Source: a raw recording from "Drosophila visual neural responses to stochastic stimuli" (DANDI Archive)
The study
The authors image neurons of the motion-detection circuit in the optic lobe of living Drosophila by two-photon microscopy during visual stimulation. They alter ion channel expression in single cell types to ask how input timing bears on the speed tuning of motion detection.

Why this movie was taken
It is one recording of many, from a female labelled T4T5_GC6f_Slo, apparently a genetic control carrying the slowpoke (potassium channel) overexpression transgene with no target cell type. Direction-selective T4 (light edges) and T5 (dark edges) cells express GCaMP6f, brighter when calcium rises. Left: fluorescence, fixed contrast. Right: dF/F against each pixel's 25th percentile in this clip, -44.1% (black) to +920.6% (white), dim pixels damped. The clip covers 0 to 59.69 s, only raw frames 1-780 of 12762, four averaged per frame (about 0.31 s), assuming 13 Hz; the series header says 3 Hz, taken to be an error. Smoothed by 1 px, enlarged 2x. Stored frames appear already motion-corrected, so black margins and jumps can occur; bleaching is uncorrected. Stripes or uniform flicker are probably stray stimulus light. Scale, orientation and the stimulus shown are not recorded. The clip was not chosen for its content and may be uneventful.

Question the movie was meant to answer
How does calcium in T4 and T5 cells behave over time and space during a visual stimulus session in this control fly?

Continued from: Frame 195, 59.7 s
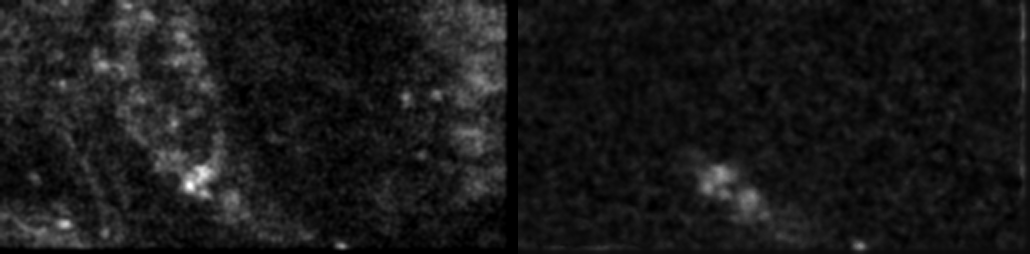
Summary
T4 and T5 cells compare differently timed inputs from neighbouring points in visual space, so motion in their preferred direction drives calcium entry. Here most labelled neurites rested between events, while one patch carried brief travelling waves. Inward waves ran from the margin past the lower tip at about 10.8 to 13.8 s and 22.8 to 26 s, and a third was under way at 59.7 s. Reversed waves ran along the flank facing the dark zone to the tip and margin at about 33.2 to 35.1 s and 45.2 to 47.1 s. Weaker local activity, in the branched process, inner ring-like group and hooked process, filled the intervals near 0 to 9 s, 25 to 32 s and 48 to 57 s. Individual groups often dimmed within about 0.6 s, probably as calcium cleared. Edges crossing neighbouring receptive fields would explain this. Focal drift changed outlines throughout, but the main events recur on schedule while the compact spots do not follow them, so calcium is the better reading even for the rise at 0.9 s.

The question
The movie answers this largely in outline. Calcium in this control fly rises in small groups of T4/T5 neurites, passes to neighbours over about one to three seconds, and returns to near baseline. Frames at 10.8 to 12.9 s, 22.8 to 25.5 s and 58.8 to 59.7 s show inward recruitment; 33.2 to 34.8 s and 45.2 to 47.1 s show the reversed order. From about 15.4 to 22.2 s and 35.7 to 44.9 s the patch is quiet. Two other control flies of the dataset are active near the same times, about 11 to 13, 23 to 25, 33 to 35, 46 to 47 and 59 s, so a shared, timed stimulus very probably drives these waves. Without its record, motion direction and speed are unknown, T4 cannot be separated from T5, and speed tuning cannot be measured. A control clip also says nothing about slowpoke's effect.

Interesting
First, waves come about every 12 s, two inward, two reversed, then inward again, and the patch's wider pattern repeats most strongly after 24 s. The intervals depend on the assumed frame rate. I am confident of the repetition, not of what was shown; stimulus logs and the remaining frames would settle it.

Second, opposite directions keep to separate, parallel bands: inward waves hardly touch the flank, and reversed waves hardly touch the inner groups. A second control carrying the same transgene shows the same arrangement. This fits neighbouring lobula plate layers, which in other work hold T4/T5 terminals with opposite preferred directions [PMC5582866], better than intermingled or weakly selective cells. Layer identity is still a guess; gratings in four directions would test it.

Third, weak dark-zone signals accompany several events, and a group at the other patch's edge rises near 8.3 and 56.6 s. Another control shows dark-zone activity running alongside its waves, so connected neurites or a second labelled neuropil are probable, with scattered light less likely. The hooked process recurs near 7.7, 31.4 and 56 s; calcium is probable, but movement triggered by the stimulus remains possible. Volumetric imaging with a static marker would help.

